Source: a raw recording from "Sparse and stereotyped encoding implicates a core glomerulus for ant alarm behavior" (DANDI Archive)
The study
The authors image odour-evoked calcium signals in the antennal lobe, the brain's first smell centre, of living clonal raider ants (Ooceraea biroi), and ask how alarm pheromones are represented across glomeruli and how alike this is between individuals.

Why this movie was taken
It is one of many recordings with alarm pheromones, general odorants or a paraffin oil control; here the general odorant isopropanol (undiluted) is given from 2.3 to 7.3 s. The ant is a transgenic female worker, 92-99 days into adulthood (ObirOrco-QF2, 15xQUAS-GCaMP6s, ie1-DsRed). Olfactory sensory neuron axons express GCaMP6s, brighter when calcium rises. Right antennal lobe; stated orientation is up lateral, right anterior, but the picture may be rotated or mirrored. Left panel: fluorescence, dim planes brightened. Right panel: rise over the first two volumes, black 0% or less to white +150%; falls are not shown, and movement or depth drift can cause speckle, patches or bright edges. Two-photon maximum projection of 8 of 33 planes (35-140 µm deep, 15 µm apart), so depth is lost. 40 volumes, about 1.2 s apart, 0 to 47.18 s; 0.385 µm per pixel. Sideways shifts were cancelled per plane; bleaching was not corrected.

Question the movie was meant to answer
Does calcium in the sensory axons change around the isopropanol stimulus, and if so where, when and for how long?

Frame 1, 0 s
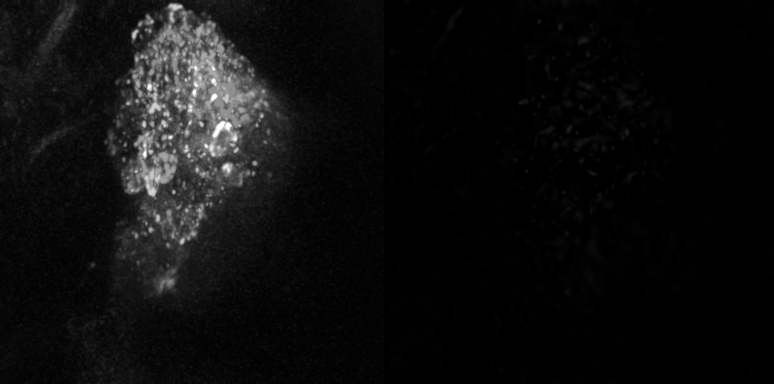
The olfactory sensory neurons of this ant's right antenna send their axons into the antennal lobe, where those sharing an odorant receptor generally converge on one glomerulus; clonal raider ants have about 500. When an odorant opens receptor-Orco channels on the antenna, the neurons depolarise and fire, and calcium enters their terminals through voltage-gated channels, driving transmitter release onto projection neurons and local interneurons. GCaMP6s reports that presynaptic calcium, so this movie shows the input to the lobe, while the unlabelled second-order cells stay dark. Isopropanol, a general odorant rather than an alarm pheromone, will test which receptor channels answer, and for how long.

The lobe is now at rest, before the odour. Labelled axons fill a tapering neuropil with dense puncta, probably terminal clusters and axon bundles, and a few rounded or ring-like units that look like individual glomeruli, though projection through depth overlays many others. Their uneven brightness cannot be read as activity, since it mixes reporter level, axon density and resting calcium. The change map holds only faint, scattered flecks, with no glomerulus standing out; because this volume is part of its own baseline, that is expected, and the flecks mark the noise and small-movement level that a real response must exceed.

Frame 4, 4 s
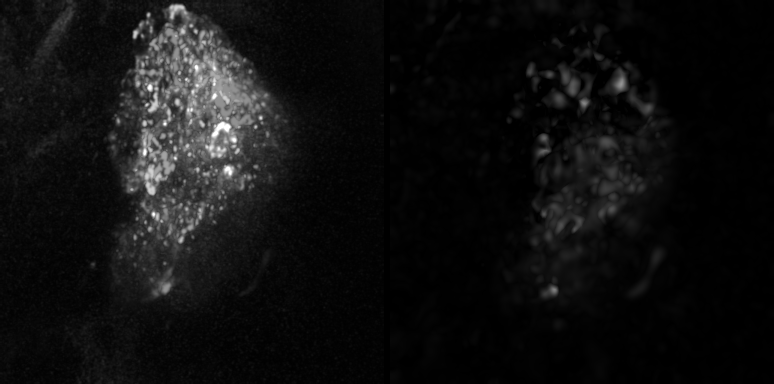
Shortly after isopropanol begins, the lobe changes abruptly, but calcium entry and tissue movement cannot yet be separated. Through odour onset the change map stays near its resting flecks. One volume later, about a second into the pulse, rounded patches rise in the tapered end of the lobe, with weaker, broader rises through its middle and a small spot near the opposite tip. Several patches are compact enough to be glomeruli, so some receptor channels have probably been recruited: odour-driven spikes would open terminal calcium channels, and GCaMP6s would report this within a volume.

The labelled axons, however, show no matching broad brightening. Their puncta and rounded units change appearance, and a faint curved strand emerges outside the lobe and also scores as a rise, suggesting that the brain shifted in depth, perhaps because the ant moved. Activated terminals should return toward baseline after the odour ends, whereas a lasting displacement should leave the patches in place.

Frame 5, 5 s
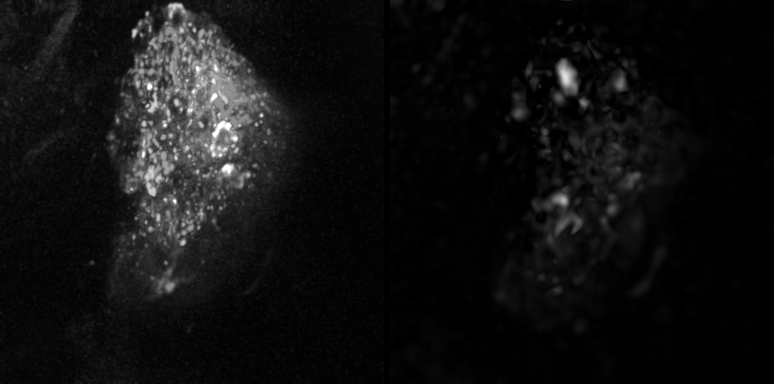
A small set of receptor channels now probably carries much of the isopropanol response, because the rises are becoming concentrated rather than spreading. About halfway through the pulse, one elongated, glomerulus-sized territory near the tapered end, about 13 µm long, climbs well above its neighbours: its mean rise goes from about 26% to 80% in one volume. Continued firing would let calcium accumulate in those terminals, and GCaMP6s, which rises over a few hundred milliseconds, would follow. A smaller patch at the lobe's near edge also grows, from about 16% to 45%, so a second channel may be answering. A compact rise strengthens beside an arch-shaped one farther down the lobe.

Meanwhile the diffuse rise through the middle breaks up, several earlier patches fade, and the strand outside the lobe weakens. Part of the first change was therefore probably a depth shift. The axon image supports calcium in the main territory: its labelled axons are about 17% brighter than before the odour, while those just around it are not. Movement of one bright structure into the sampled planes is not excluded.

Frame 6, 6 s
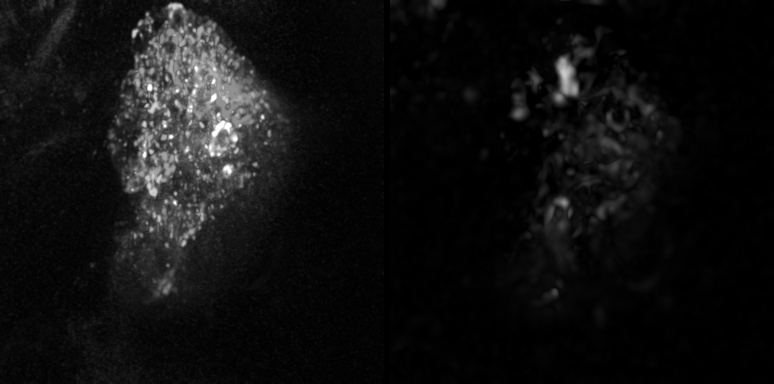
The strongest input channel is holding its response while isopropanol is still flowing. The elongated territory near the tapered end keeps its place and shape and stays about as high as a volume ago, with its lower part filling in. Its sensory terminals have probably reached a plateau, with calcium entry from continued firing roughly matched by extrusion, although GCaMP6s's slow decay would also smooth any dip between volumes. A small round unit touching it strengthens by about half, and the patch at the lobe's near edge keeps rising, so these may be additional glomeruli with sustained input.

Elsewhere the pattern is unstable. The patch on the opposite side of the tapered end has largely faded, and curved, ring-like rims now appear through the middle. The arch farther down has given way to a partial ring beneath a persistent compact rise, so the arch was probably a movement edge rather than a responding glomerulus. Tissue is evidently still shifting, which makes the stable territory the better evidence for calcium, but recovery after odour offset remains the test.

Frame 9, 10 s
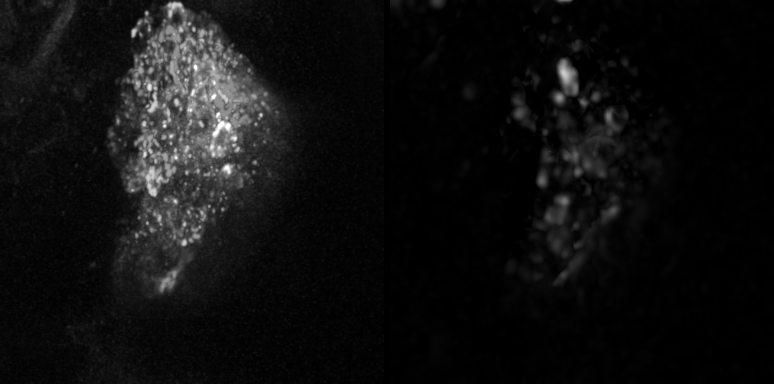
The strongest input channel outlasts the odour but has begun to decline. Isopropanol stopped at 7.3 s; the elongated territory held its plateau for one more volume, and by about two seconds after offset its mean rise has slipped from about 85% to 70%, with the lower half falling most. The patch at the lobe's near edge falls at the same time, from about 55% to 44%, while the small unit touching the territory persists. The remaining calcium may reflect odour lingering around the antenna or neurons that keep firing. GCaMP6s's slow decay, typically around a second in other neurons (about 0.7 s in mouse sensory neurons, PMC5898788), would add to this, but a lasting depth shift is still possible.

Farther down the lobe the pattern switches between volumes: the compact rise I called persistent nearly vanished around odour offset, then returned broader, so it is weaker evidence for sustained input. A strand along the lobe's far edge came, faded and returned, which fits movement. Several small rounded rises in the middle have lasted two volumes after offset; late calcium or a new tissue position could explain them.

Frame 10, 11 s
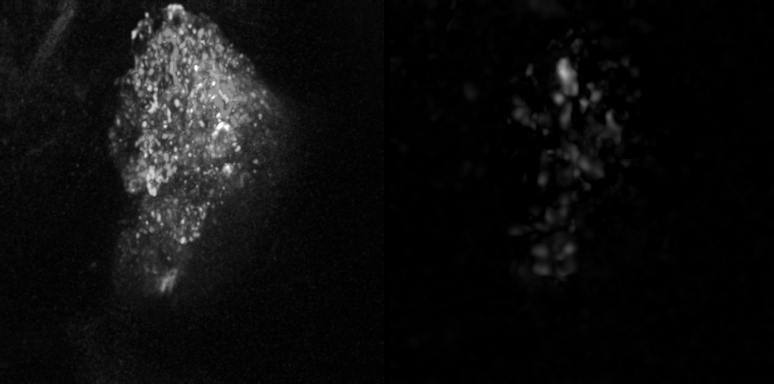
The strongest input channel is recovering, but slowly. Nearly four seconds after isopropanol stopped, the elongated territory is in the same place and still the highest rise, though its mean is now about 70% of the plateau and its lower part has dimmed most. The small unit touching it and the near-edge patch have weakened too. If firing in these sensory neurons is declining, pumps and exchangers would now be clearing terminal calcium faster than it enters. GCaMP6s decay alone would probably have produced a larger drop by now, so lingering odour or continued firing is likely if this is calcium.

The rest of the lobe reorganises within one volume, which fits another depth shift better than fresh odour input. The far-edge strand and the compact rise farther down disappear, the ring in the middle loses its form, and a cluster of rounded rises appears near the opposite tip. In the axon image, the faint strand outside the lobe also changes shape. The new cluster could be late-responding glomeruli only if it persists.

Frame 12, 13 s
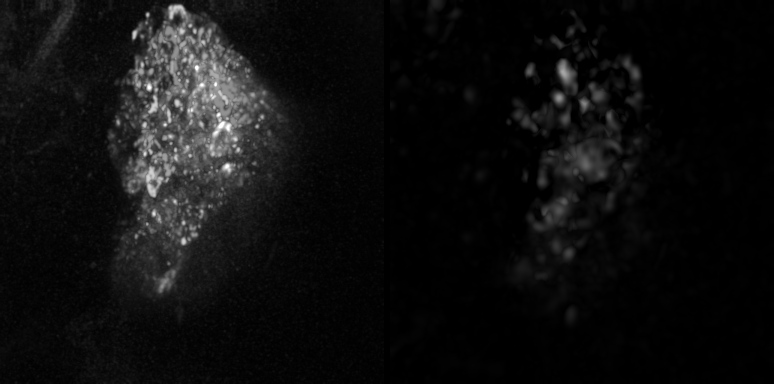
The strongest input channel keeps recovering. About six seconds after isopropanol stopped, the elongated territory remains in place, but its mean rise has fallen to a little under 60% of the plateau and its area has shrunk; only its core stays near 90 to 100%. The small unit touching it, in contrast, has strengthened over two volumes. A steady fall spread over several volumes fits calcium slowly leaving these terminals while odour lingers or firing tapers. The axon image still differs from its pre-odour pattern, so a lasting displacement alone would not predict this decline.

The cluster near the opposite tip vanished within one volume, failing the persistence test, so late-responding glomeruli are unlikely there. Next, a broad, hazy rise with a curved rim spreads through the middle of the lobe, with a second patch below it. Late recruitment of many sensory axons is possible, but movement is more likely: the axons show no comparable brightening, and a faint spot emerges just beyond the tip in both views, probably tissue entering a sampled plane.

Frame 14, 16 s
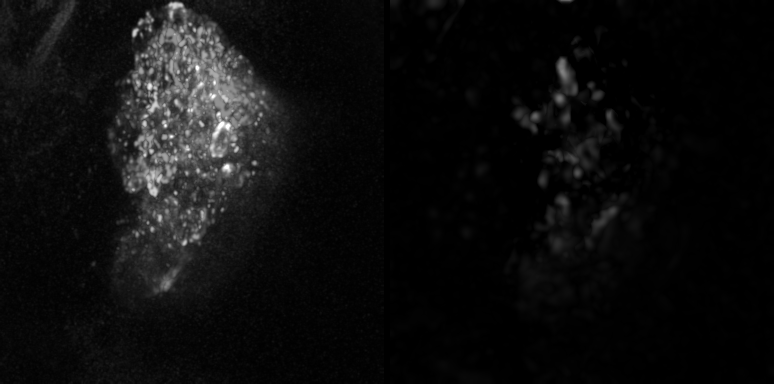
The broad, late rise through the middle of the lobe was probably movement rather than recruitment of many sensory axons. It breaks into a wedge and curved fragments within one volume and is mostly gone by the next, while the far-edge strand returns and the spot beyond the opposite tip disappears. The axon image changes too: a ring-like unit in the middle becomes sharper, as expected if the lobe moved to another depth.

The strongest input channel declines smoothly through this reorganisation. Nearly nine seconds after isopropanol stopped, the elongated territory is still the highest clear rise within the lobe, but its mean is now just under half the plateau. The near-edge patch stands at a little over half its peak and the small unit touching the territory has weakened. A fall that runs on while the surrounding tissue jumps favours terminal calcium draining slowly, perhaps because odour lingers or firing continues at a lower rate. Partial loss of the glomerulus from the sampled planes could still contribute.

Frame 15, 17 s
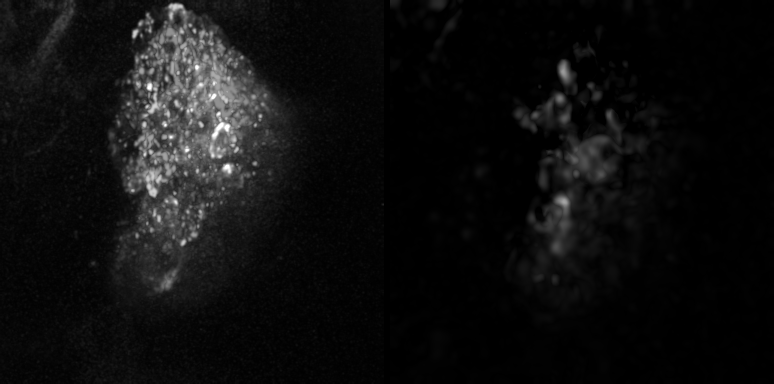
The brain has probably shifted depth again, with no sign of new odour input nearly ten seconds after isopropanol stopped. Within one volume the broad, rimmed rise returns through the middle of the lobe, and a ring with a bright compact cap forms farther down, while the far-edge strand disappears. Changes this fast and this scattered fit tissue displacement, perhaps from muscle contraction or haemolymph pumping, better than sensory axons firing afresh. The cap now rivals the elongated territory, so height alone cannot identify a response.

The strongest candidate input channel still holds its place, but its mean rise is down to a little over 40% of the plateau. Its upper part is unchanged this volume, while its lower part dims by about a third. Uneven dimming could be slow calcium clearance from some terminals, or part of the glomerulus leaving the sampled plane during this shift.

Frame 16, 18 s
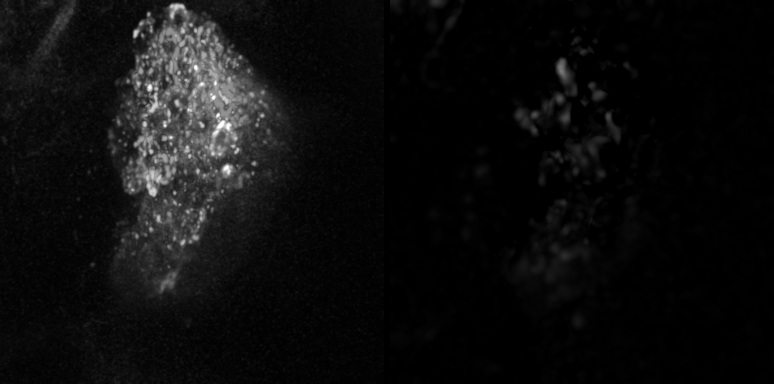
The tissue has probably shifted again, because the cap farther down the lobe collapses from one of the highest rises to a faint trace within a single volume. Calcium clearance read through GCaMP6s would more likely leave a dimmer cap of the same shape, but its ring disappears too. The broad, rimmed rise in the middle shrinks to curved fragments, a weak haze spreads toward the opposite tip, and an arch of labelled axons breaks into separate puncta, all consistent with a different depth being sampled.

The candidate input channel keeps its place about eleven seconds after isopropanol stopped, and its decline continues: the upper part dims by about a fifth, the lower part stays as weak as a volume ago, and the mean is about a third of the plateau. The small unit beside it drops by about a third, while the near-edge cluster persists. Unlike the cap, these units dim gradually and in place, which fits slow loss of terminal calcium better than tissue leaving the sampled planes.

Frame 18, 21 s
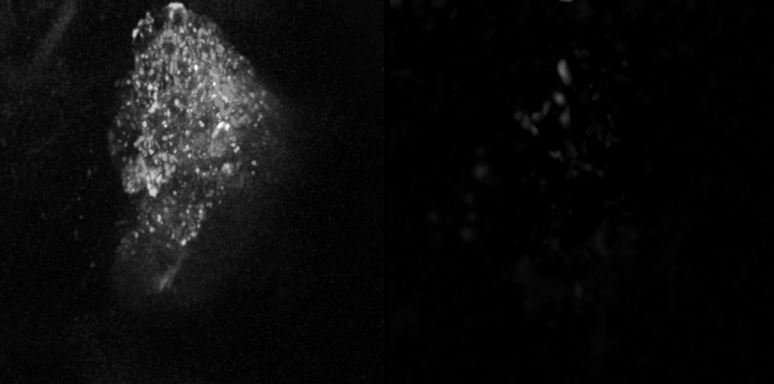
The lobe is quietening, leaving a small set of candidate input channels standing out about thirteen seconds after isopropanol stopped. Over two volumes the curved fragments and haze through the middle of the lobe shrink to flecks, and a wedge farther down appears and vanishes within one volume. The whole lobe is also about 12% dimmer than before the odour, from bleaching or a change of depth, and this alone would push weak rises below zero. The axon image is not clearly closer to its pre-odour pattern, and a ring-like unit loses its lower part, so the quiet is not proof that the tissue has settled.

The elongated territory keeps its place but is slim and much lower, with a mean rise about a fifth of the plateau and a core about half its peak. The round unit below it has fallen in parallel, and the near-edge cluster remains compact. Their gradual joint fall fits terminals slowly clearing calcium. Faint round spots outside the neuropil persist and one strengthens slightly, so displacement is not fully reversed.

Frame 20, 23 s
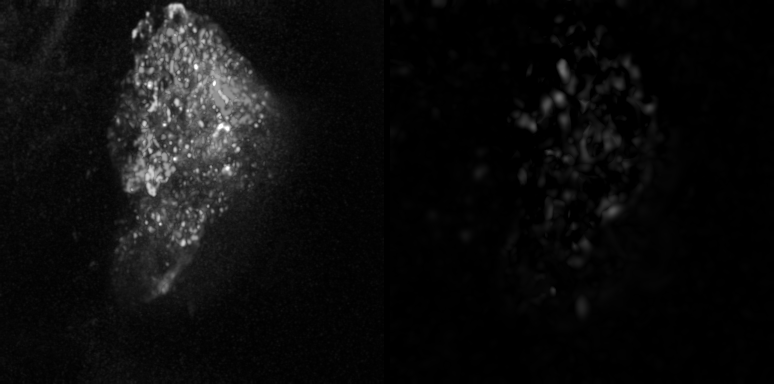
The quiet was short-lived: the lobe stays quiet for one more volume, then probably shifts in depth again, nearly sixteen seconds after isopropanol stopped. Within that single volume, fine flecks, curved rims and small patches rise across almost the whole neuropil, with a compact rise at its far edge and a spot near the opposite tip. Odour-driven input would be expected to fill particular glomeruli, not outline fragments everywhere. The axon image agrees, because its pattern changes as much as it did at odour onset: the bright arch shortens and breaks up and the strand near the opposite tip looks longer. A spontaneous burst across many sensory axons is possible but less likely.

The elongated territory falls to about a sixth of its plateau, then rebounds to nearly a third during the shift, and the round unit below it rebounds too. Because they rise together with the flecks, the rebound is probably movement rather than renewed firing. In the near-edge cluster the strongest spot fades while an adjacent one brightens, as if different tissue had entered the sampled planes.

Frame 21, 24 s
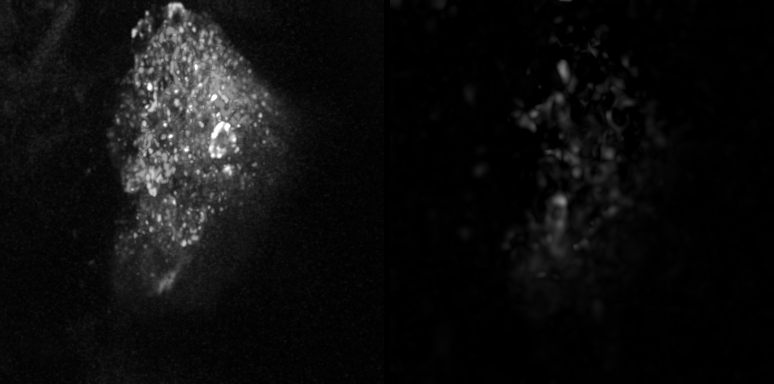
The brain is probably swinging back to a depth it has visited before, with no sign of new odour input nearly seventeen seconds after isopropanol stopped. Within one volume the capped ring farther down the lobe returns much as it looked at 17 s, haze spreads toward the opposite tip, and the compact far-edge rise largely fades. In the axon image, the broken arch becomes a nearly complete bright ring. In honeybees, sensory axons end mainly in a glomerulus's outer rim, so this ring may be one glomerulus now sampled through its middle. A shape that vanishes and returns alongside such changes fits repeated displacement better than fresh firing.

The elongated territory stays at the rebounded level, with a mean about a third of its plateau, close to where it stood at 18 to 19 s. The round unit below it dims as its neighbour becomes a wedge, but remains above its level of two volumes ago. Both therefore ride on the current shift, and neither shows that new calcium has entered; the underlying trend since offset is downward.

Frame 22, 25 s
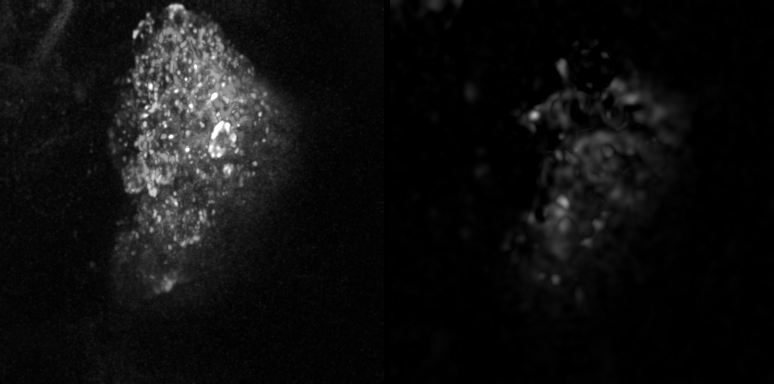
The lobe has probably shifted or tilted in depth again, nearly eighteen seconds after isopropanol stopped. A broad haze with curved rims spreads through the middle to the far edge, while much of the tapered end falls quiet. The capped ring breaks into separate rounded spots, and one near-edge spot jumps from about 40% to 90%. The strand outside the lobe strengthens, and the strand near the opposite tip shortens to a spot. Fresh sensory firing would not explain those structural changes.

The strongest candidate input channel thins and dims while keeping its place. This ends the brief rebound of the last two volumes and returns the elongated territory to about the level it had already reached at 21 s, roughly a quarter of its plateau, so it continues a long decline rather than breaking a plateau. The round unit below it halves. Slow calcium clearance explains the overall fall, while part of this one-volume step is probably tissue leaving the sampled planes.

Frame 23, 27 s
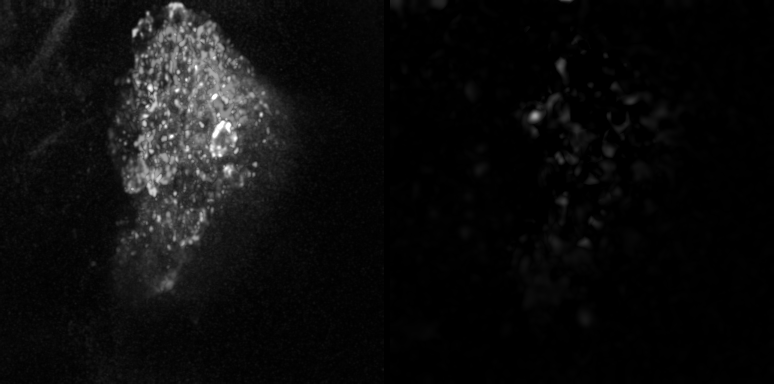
The lobe has probably shifted depth again, ending the broad rise through its middle rather than sensory axons there switching off together. Within one volume the haze and its curved rims break into small fragments, and the rounded spots left by the capped ring mostly disappear. In the axon image, the bright arch looks more nearly closed into a ring, the strand near the opposite tip lengthens, and a thin strand beside the lobe becomes clearer, all structural changes that calcium alone would not explain.

The strongest candidate input channel keeps declining: more than nineteen seconds after isopropanol stopped, the elongated territory is thin and dim in the same place, with a mean rise about an eighth of its plateau. The round unit below it is almost gone. The near-edge spot is now the highest rise, holding the level it reached a volume ago while everything else falls. It lies about 6 µm from the near-edge patch that rose with the odour, and it came up with a tissue shift, so displaced tissue is more likely than fresh input.

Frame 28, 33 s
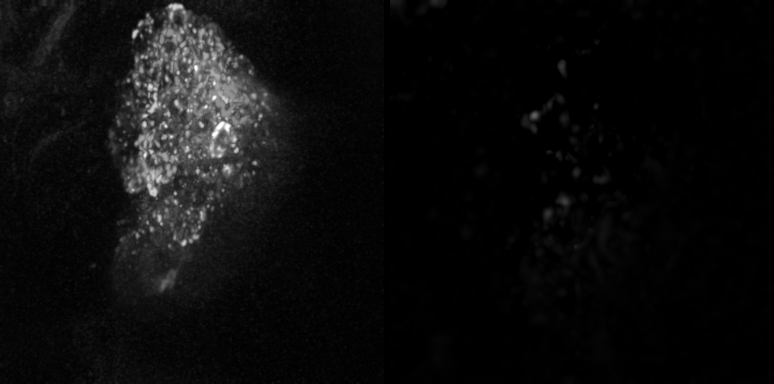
The brain is probably still moving in and out of the sampled planes, with no sign of fresh odour input more than 25 seconds after isopropanol stopped. A strand along the lobe's far edge appears, nearly vanishes, returns and vanishes again in successive volumes. Such alternation could come from rhythmic motion, perhaps pumping or breathing, sampled too slowly to follow. A curved band through the middle builds over four volumes, then disappears within one, leaving a quiet lobe with two small rises farther down. In the axon image, the bright ring opens into an arch and a dark seam crosses the lobe below it, possibly tissue jumping while a plane was scanned.

The elongated territory stays thin and dim in place through these changes and drifts lower, its core falling from about 45% to 30%. That the strand and band switch on and off while the territory only fades makes slow calcium clearance more plausible, though bleaching, which has helped dim the whole lobe by nearly 10%, lowers it too. The near-edge spot also weakens, but both remain visible, so recovery is incomplete.

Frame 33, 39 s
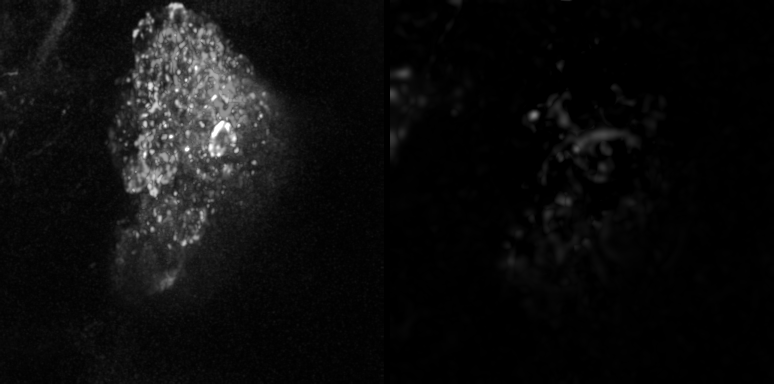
The strongest candidate input channel keeps fading: more than 31 seconds after isopropanol stopped, the elongated territory is only a small, faint spot in its original place. It reappears in the same place after a brief lobe-wide upheaval, when patches flare through the tapered end and middle for a single volume and then mostly clear, and it is dimmer afterwards. A gradual decline across several tissue positions fits slow calcium clearance from these terminals, with bleaching adding to the fall.

The rest still looks like movement. The far-edge strand builds over three volumes and then vanishes, so it does not keep the volume-by-volume alternation I suggested might be rhythmic. A curved band then grows over a partial ring in the middle as the labelled arch closes into a brighter ring. New spots appear well outside the near edge of the lobe in both views, probably other tissue entering the sampled planes. The near-edge spot dims during the upheaval and then rebrightens, making it a poor candidate for lasting odour input.

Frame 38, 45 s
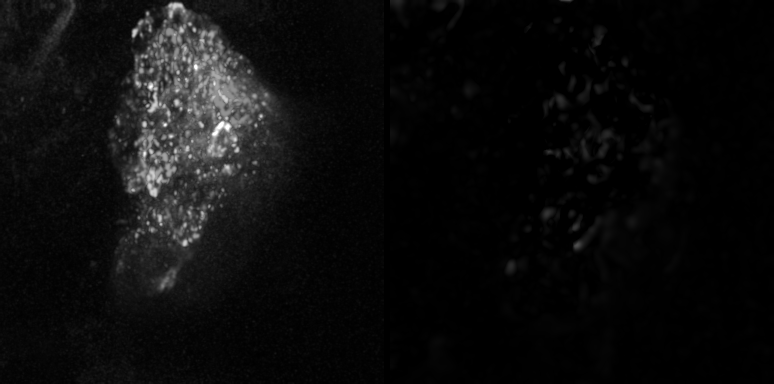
The strongest candidate input channel is now no longer distinguishable from background, nearly 38 seconds after isopropanol stopped. The elongated territory's last small spot is still visible at 41 s, but from 42 s onward nothing in its place exceeds the surrounding flecks. Over tens of seconds this is probably terminal calcium returning to rest, though far more slowly than GCaMP6s decay alone. Bleaching has helped dim the whole lobe by about 10% and hides a small remainder: against the rest of the lobe, the territory's axons are still a few percent brighter than before the odour.

The near-edge spot fades over the same few volumes, but so do the spots outside the lobe, so shared displacement probably contributes to its loss. The tissue is still moving: the curved band clears, flecks flare across the tapered end and middle, and the far-edge strand appears, vanishes and partly returns as the labelled ring opens into an arch. A spot near the opposite tip newly persists, too late to suggest odour input. The movie therefore supports, without proving, one dominant long-lasting response with smaller parallel ones in the round unit and the early near-edge patch.

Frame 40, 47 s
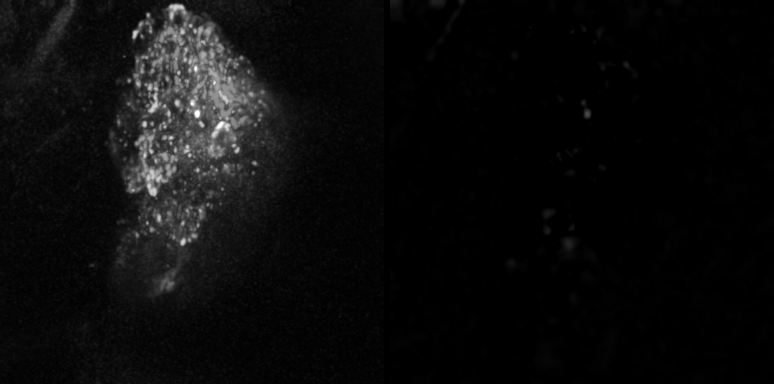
The lobe ends quiet, with no sign of odour input returning nearly 40 seconds after isopropanol stopped. Most flecks in the tapered end and middle clear within one volume, the far-edge strand breaks into patches and disappears, and the spot near the opposite tip fades, so it was not lasting input. The strand outside the lobe returns as a thin line, so the tissue is still shifting. The lobe is also about 15% dimmer than at the start, from bleaching or depth, which adds to the quiet.

One punctum in the middle brightens sharply over the last two volumes in both views. It is far smaller than the candidate territory, so a terminal cluster may be firing spontaneously, or an axon may be entering a sampled plane.

The elongated territory does not reappear, and against the rest of the lobe its axons are back within a few percent of their pre-odour brightness. One main input channel probably responded within about a second or two of odour onset, plateaued until just after offset, and faded over tens of seconds, with smaller units following a similar course. With a single trial and persistent movement, repeated isopropanol and paraffin oil trials would be needed to confirm it.

